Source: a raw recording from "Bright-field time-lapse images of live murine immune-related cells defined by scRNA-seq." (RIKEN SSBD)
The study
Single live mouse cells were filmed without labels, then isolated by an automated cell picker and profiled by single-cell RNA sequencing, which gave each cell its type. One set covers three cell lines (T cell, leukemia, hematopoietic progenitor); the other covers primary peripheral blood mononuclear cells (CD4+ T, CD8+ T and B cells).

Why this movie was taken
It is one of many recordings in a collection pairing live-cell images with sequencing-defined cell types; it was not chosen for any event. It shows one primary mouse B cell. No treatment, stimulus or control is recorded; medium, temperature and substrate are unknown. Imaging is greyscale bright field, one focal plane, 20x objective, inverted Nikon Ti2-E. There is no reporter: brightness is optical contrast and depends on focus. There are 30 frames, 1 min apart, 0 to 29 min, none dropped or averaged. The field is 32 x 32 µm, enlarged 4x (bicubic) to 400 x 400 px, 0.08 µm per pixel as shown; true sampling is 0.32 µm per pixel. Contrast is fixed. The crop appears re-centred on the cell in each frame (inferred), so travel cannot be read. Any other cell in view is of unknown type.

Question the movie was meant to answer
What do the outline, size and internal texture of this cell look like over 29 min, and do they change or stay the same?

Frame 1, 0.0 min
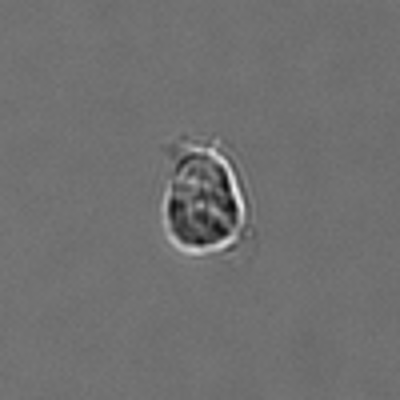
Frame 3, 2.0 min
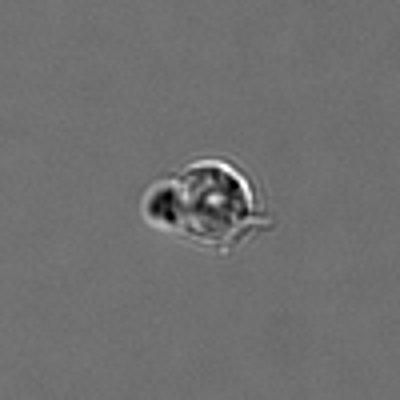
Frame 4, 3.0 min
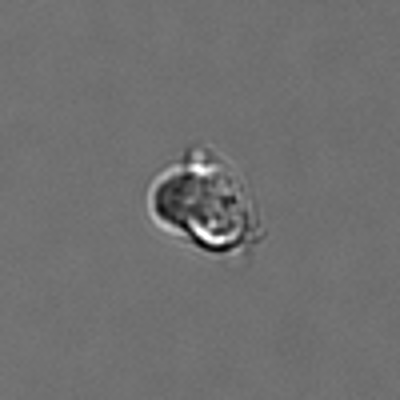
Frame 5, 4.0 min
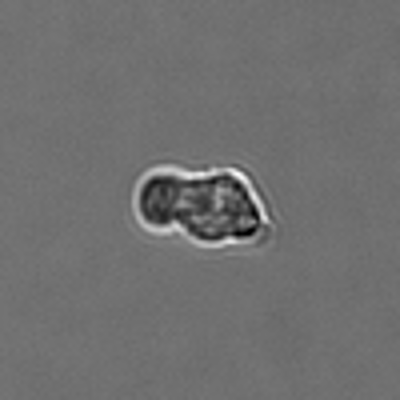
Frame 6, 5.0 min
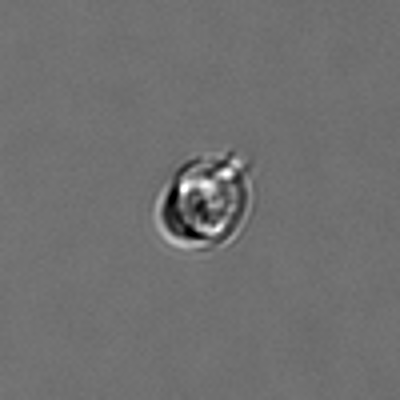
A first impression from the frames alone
The B cell repeats crawling-like stretch-and-return cycles around one spot without net travel. Seen: egg-shaped, waisted or two-lobed forms (2, 4, 9, 11, 13-14, 17, 20-21, 26 min) alternate with compact forms (5, 7, 10, 12, 15-16, 18, 22-24, 28-29 min). Most changes take one minute. Earlier tracking against the fixed background put compact centres within about 0.7 µm of one place and stretched centres up to about 3 µm out, with the smooth lobe staying behind. Established: crawling lymphocytes lead with a ruffled front and trail a uropod, and rear release needs Rho signalling and contractility. Inference: the front works but the rear does not release, so each advance is pulled back. A sticky spot, a tether, or an untethered cell cycling its shape could look similar.

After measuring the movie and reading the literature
B cell stretches repeatedly from one held spot
In one filmed mouse B cell, the cell repeatedly stretches out and rounds up again over 29 minutes while its smooth end stays within about a micrometre of one point, as if held there, although what holds it was not seen.

First, the limits. This is one B cell. The contact zone was not imaged, so attachment is inferred. Of six movies examined, one shows the full behaviour. No regular rhythm was found, stretching fades from 12 of 15 frames to 5 of 15 (P = 0.008), and a test of which end leads, in a CD8+ T cell of similar shape, was inconclusive once shared drift was allowed for (20 of 26 steps, P = 0.085).

What is seen is nonetheless clear. The cell becomes egg-shaped, waisted or two-lobed, then rounds up, and stretches again. The depositors' crop follows the cell, so it could hide travel. Background texture removes that doubt: all 435 frame pairs agree to a few hundredths of a native pixel. In two other movies settled specks stay put in the same kind of background frame. Against it this cell ends within 2 um of its start. The other five travel, although one B cell was nearly still for its first 18 minutes.

One end barely moves. In the 17 stretched frames the smooth dark end scatters by 0.8 um, the centroid by 2.0 and the other end by 4.0; swapping end labels at random almost never does as well (P <= 5e-5). A scan along the cell's axis, which does not assume the answer, puts the stillest point at or just inside the lobe. The cell rounds up about 0.4 um from the same place, and stretched centres reach 3.4 um before returning.

A small local attachment under that end is the simplest explanation (about 0.70). A free cell should not move its centre out and back while one end stays fixed. Extensions favour the right side, 15 of 17, so a flow or gradient may bias them, but they range from up to down and two go left. A tether, an adhesive patch and hidden debris cannot be told apart.

The first reader linked this to rear release by Rho and contractility. That cause is untested and does not fit well: blocking ROCK, myosin or adhesion turnover leaves elongated cells with attached rears, whereas this cell rounds up and never exceeds 10.7 um.

The nearest paper opened, PMC2994845, shows T cells held by the rear when calpain is blocked. What is left as new is an untreated primary B cell returning repeatedly to one spot, in one cell. The record does not mention it and no paper was found. Counting held cells in the uncropped fields and imaging the contact would decide whether this is B-cell behaviour or merely a sticky spot.

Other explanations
1. Re-centred crop creating a false "no travel": rejected; measured against background, and the same method finds up to about 200 um in other movies with debris fixed. <0.03.
2. Free cell cycling its shape: for, no net travel; against, centroid moves up to 3.4 um and returns while the lobe does not recoil. About 0.07.
3. Pit, or an attachment patch wider than the lobe: for, also gives a home spot; against, the body leaves it by 3 um and the fixed point lies at the lobe. About 0.10.
4. Membrane tether or debris bead instead of an adhesion patch: not separable; within the 0.70.
5. Failed rear release from low Rho or myosin activity (a cause, overlapping the main reading): against, prompt rounding, short tail. About 0.10.
6. Steady flow pulling an attached cell: for, 15 of 17 extensions in the right half; against, they span up, right and down, with 2 to the left, and the cell rounds up between. About 0.08 as sole cause; it would still need an attachment.
7. Dying, blebbing cell: for, the lobe looks bleb-like and stretching fades; against, area 44.1 vs 42.0 um2 in first and last ten frames, ruffles. About 0.05.

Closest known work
Nearest: PMC2994845 (opened): T cells on ICAM-1 with calpain blocked keep the trailing edge attached, elongate, then rupture the link. Same: front works, rear held. Differs: T cells, drug, thin tails, they still advance. Left as new: an untreated primary B cell that returns to round over one spot and extends again, in 1 cell.
PMC9763939 (opened): B-leukaemia lines in confinement; ROCK inhibition gives elongated adherent cells, ascribed to uropod de-adhesion defects. Differs: malignant, confined, drug, elongated.
PMC3808352 and PMC9630475 (opened): neutrophils with uropod retraction defects; the first cites rear membrane anchored to the substratum. Differ: elongated; no repeated rounding at one spot in passages read.
PMC13694715 (opened): GPR84-deficient neutrophils tethered to vessel walls, undulating tails or arrested spheres. Differs: mutant, in vivo.
PMC7010256 (opened): CLL cells polarise spontaneously and polarised ones migrate faster; no rear-held cells in passages read.
PMC8058417 (opened): active VLA-4 polarised to the rear of crawling lymphocytes; a possible molecule only.
PMC3153890 (opened): uropod retraction is needed for persistent T-cell motility.
Not opened: PMC10431918, PMC9627044, PMC2808253.

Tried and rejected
Rhythm: not found; it is also undersampled at one frame a minute. CD8+ T cell as a polarity control: inconclusive after shuffling (P = 0.085), so it is no longer used as support. Earlier claim that extensions reach all four quadrants: wrong, none is up-left. Earlier claim that all five other cells travel directly: narrowed, as plate6_90 was nearly still for 18 min. Re-centring: rejected. Absolute linkage of first to last frame failed in the fast movies because crops stop overlapping, so short links were summed; one CD8+ link (index 9) is missing. Lobe labels have low contrast at 2, 4 and 21 min; removing weak frames or hand marking (not blind) agrees. Debris under the lobe cannot be seen.
Processing: the data are single-plane and unaveraged; bicubic enlargement and fixed contrast cannot move one end to a fixed background point. Re-centring could hide travel, which is why background was used. One-minute sampling can hide intermediate shapes, so how each return happens is unseen.

